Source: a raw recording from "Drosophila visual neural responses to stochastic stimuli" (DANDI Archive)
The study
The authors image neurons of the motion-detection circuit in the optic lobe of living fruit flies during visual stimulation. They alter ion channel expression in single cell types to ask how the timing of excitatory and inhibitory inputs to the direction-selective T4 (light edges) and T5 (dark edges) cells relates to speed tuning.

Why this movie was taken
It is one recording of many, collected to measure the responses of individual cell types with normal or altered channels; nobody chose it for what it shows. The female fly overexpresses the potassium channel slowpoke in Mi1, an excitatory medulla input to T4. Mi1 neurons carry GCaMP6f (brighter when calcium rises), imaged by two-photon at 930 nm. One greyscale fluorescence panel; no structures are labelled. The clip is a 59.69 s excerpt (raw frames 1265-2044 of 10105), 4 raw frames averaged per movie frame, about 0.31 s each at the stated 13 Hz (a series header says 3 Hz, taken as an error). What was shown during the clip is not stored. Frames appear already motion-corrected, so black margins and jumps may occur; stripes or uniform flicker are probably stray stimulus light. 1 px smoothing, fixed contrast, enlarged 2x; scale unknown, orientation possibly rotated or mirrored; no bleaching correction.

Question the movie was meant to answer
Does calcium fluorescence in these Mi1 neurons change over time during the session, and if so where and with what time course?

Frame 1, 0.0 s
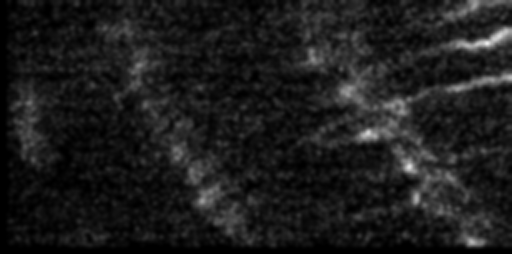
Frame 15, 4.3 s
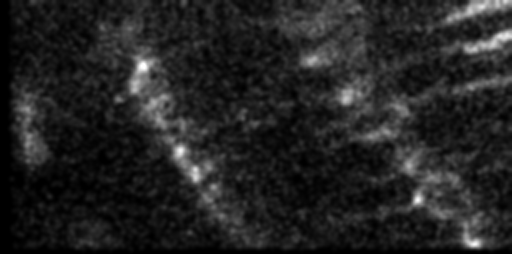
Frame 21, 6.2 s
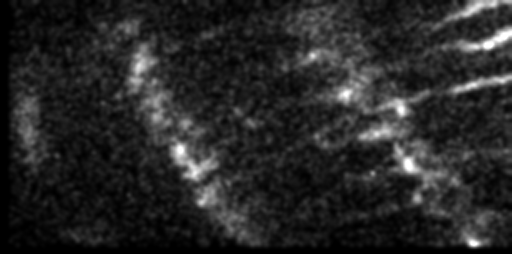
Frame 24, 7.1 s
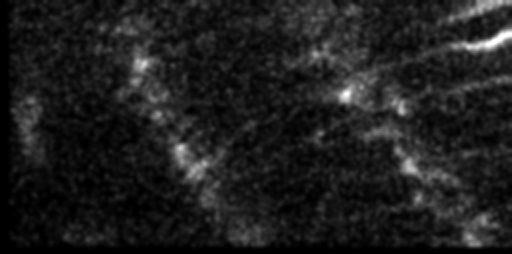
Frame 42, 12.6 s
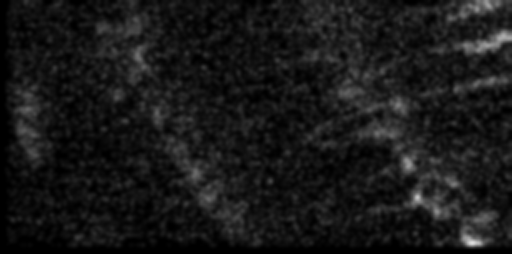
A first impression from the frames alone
Probable Mi1 output arbors stay nearly flat while M5 directly above them doubles. Seen: the outer M5 bead and the outermost M1 arbors brighten strongly in every high period (4.3, 18.5, 28.9, 39.1, 47.7 s). The M9-10 patch differs by only a few percent between periods, and its clearest rises come near 3.4 and 30.5-31.1 s, with the loop columns. Thin neurites reach the outer M5 bead obliquely from the M1 side, and the same line continued inward points to this patch. By geometry the patch should belong to the strongly cycling columns, but its timing matches other columns. Known: light flashes raise Mi1 calcium in M1, M5 and M9-10 alike (reference in the summary). Inference: the patch may come from columns in another plane, or calcium entry in the output arbors may be weakened. Overexpressed slowpoke could do that by limiting depolarisation at the terminals, but there is no control.

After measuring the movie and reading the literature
Inner Mi1 patch barely follows M5 calcium cycle
In one fly, a short strip that is probably Mi1 output branches rose only about 6-13% during a 10-second cycle that roughly doubled the signal in the M5 row, most likely because the strip belongs to other, weakly driven columns, although this could not be tested.

The deciding test is missing: nothing in these movies shows that the inner patch and the M5 beads belong to the same Mi1 cells. There is no z-stack, single-cell label or unmanipulated control, and only one fly shows both structures.

What is seen. Mi1 receives light-ON input in the outer medulla and contacts T4 in M9-10. M5 follows a cycle of about 10 s: it rises in 6 of 6 high periods over the preceding low, while the patch, probably M9-10, does so in 3 of 6. The outer M5 bead gains 90%, the patch 6%, or 7-11% with other backgrounds, near the limit of the shift null. Injected M5-sized changes were recovered. The second recording of the same fly gives 11-13% against about 100%, with a small fitted cycle. 'Nearly flat' is right; 'flat' is too strong. The patch is live: it rises 1.3-1.5-fold in the two strong loop events. It does not track the loop in general: without those events r is 0.17, and a rise at 48-49.5 s comes with M5 high and the loop low.

What is inferred. The patch is probably output of neighbouring columns that the stimulus drives weakly, because one plane cuts M5 and M9-10 in different columns (about 65%). The inner row is dark where the arbors of the strongest M5 columns should be. Weakly cycling tissue also exists distally: loop -13%, blurred zone +12%, upper-left M5 group +27%. In low states the patch resembles the upper-left group (0.71) and blurred zone (0.60) more than the outer M5 bead (0.35) or the outer M1 arbor (-0.02); the ranking holds in the second recording, more weakly (0.64, 0.45, 0.44, 0.07).

What speaks against this. Neurites extended inward land near the patch. All three bright inner structures in this plane cycle weakly or not, as a layer-wide difference would predict. In high states the outer M5 bead matches the patch at least as well (0.43 against 0.37). The upper-left group cycles more than the patch. I therefore leave 17% for a compartment difference, of which slowpoke is one untested cause.

Averaging four frames cannot hide a 5 s state; single-plane sampling could produce the mismatch.

Literature. The nearest paper opened reports weaker proximal-layer responses in C2 and C3, not Mi1. The source paper could not be opened, and its record makes no layer comparison. This is a sound measurement in one fly with a probably ordinary explanation.

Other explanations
(a) Compartment difference within the same Mi1 cells (calcium in M9-10 follows little of the cycle that doubles M5), normal or due to slowpoke: about 17%. For: rough alignment; the outer M5 bead still correlates at 0.35-0.44 in low states; three of three inner structures cycle weakly or not, in two recordings of one fly. Against: the M1 loop also does not cycle; low-state activity resembles other columns; the patch still rises 1.3-1.5-fold in events. Decisive tests (traced single cells, controls without slowpoke) cannot be run here.
(b) The patch is not Mi1 output (another labelled cell type or structure): about 8%. For: diffuse texture, no continuity. Against: inner row parallel to M5, calcium-like events.
(c) Blur or mixed driven and undriven arbors dilute a real response: about 9%. For: the rise is local to y100-130, and dim tissue above may cycle. Against: the patch is about 105 units above local dark tissue, so dilution would have to be about tenfold; other events remain visible.
(d) Motion, clipping or bleaching: about 1%. Shifts at most 1.7 px, slope -1% per minute; no patch pixel at 255 and 0.04% at 0.

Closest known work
Nearest: PMC13211874 (opened, passages). Same method; C2 and C3 flash responses are reported weaker in proximal medulla layers than in M1. Mi1 was also imaged with flashes, but the passages read give no Mi1 layer comparison. Left as new: a nearly uncoupled inner Mi1 patch in one slowpoke fly, if the columns match, which is untested.
PMC6079023 (opened, passages): Mi1 calcium in layers 8-10 falls when L1 is activated ex vivo, so the proximal arbor can report calcium change; no M5 comparison, no slowpoke.
PMC7655108 (opened, passages): Mi1 dendrites in M1 and M5; compartment identity only.
PMC7485980 (opened, passages): nothing on Mi1 layer responses in the passages.
PMC8371135 (opened, passage): not relevant to layers.
PMC9474608 and PMC5606228 (not in the open collection); the latter was a lead from memory and is untested.

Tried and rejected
- Patch dead or saturated: rejected.
- Too noisy to detect cycling: rejected by injection.
- Strictly flat: rejected as too strong; +6 to +13% by background and recording, with a small fitted cycle in the second recording.
- Delayed copy of M5: rejected, correlation peaks at zero lag.
- Patch belongs to the loop columns: not supported beyond two events.
- 'Only two inner patches': corrected; a third corner spot is visible in the second recording.
- Low-state match due to shared brightness: a dark-tissue signal does not remove it, but a shared change in gain was not excluded.
- Other genotypes as controls: rejected.
- Projection, averaging, excerpting: each frame is four averaged raw frames of one optical plane, so no projection mixes layers; 0.31 s averaging cannot hide a 5 s high state. The single plane itself can create the mismatch. The excerpt covers six cycles of a longer session, so other stimuli are untested.

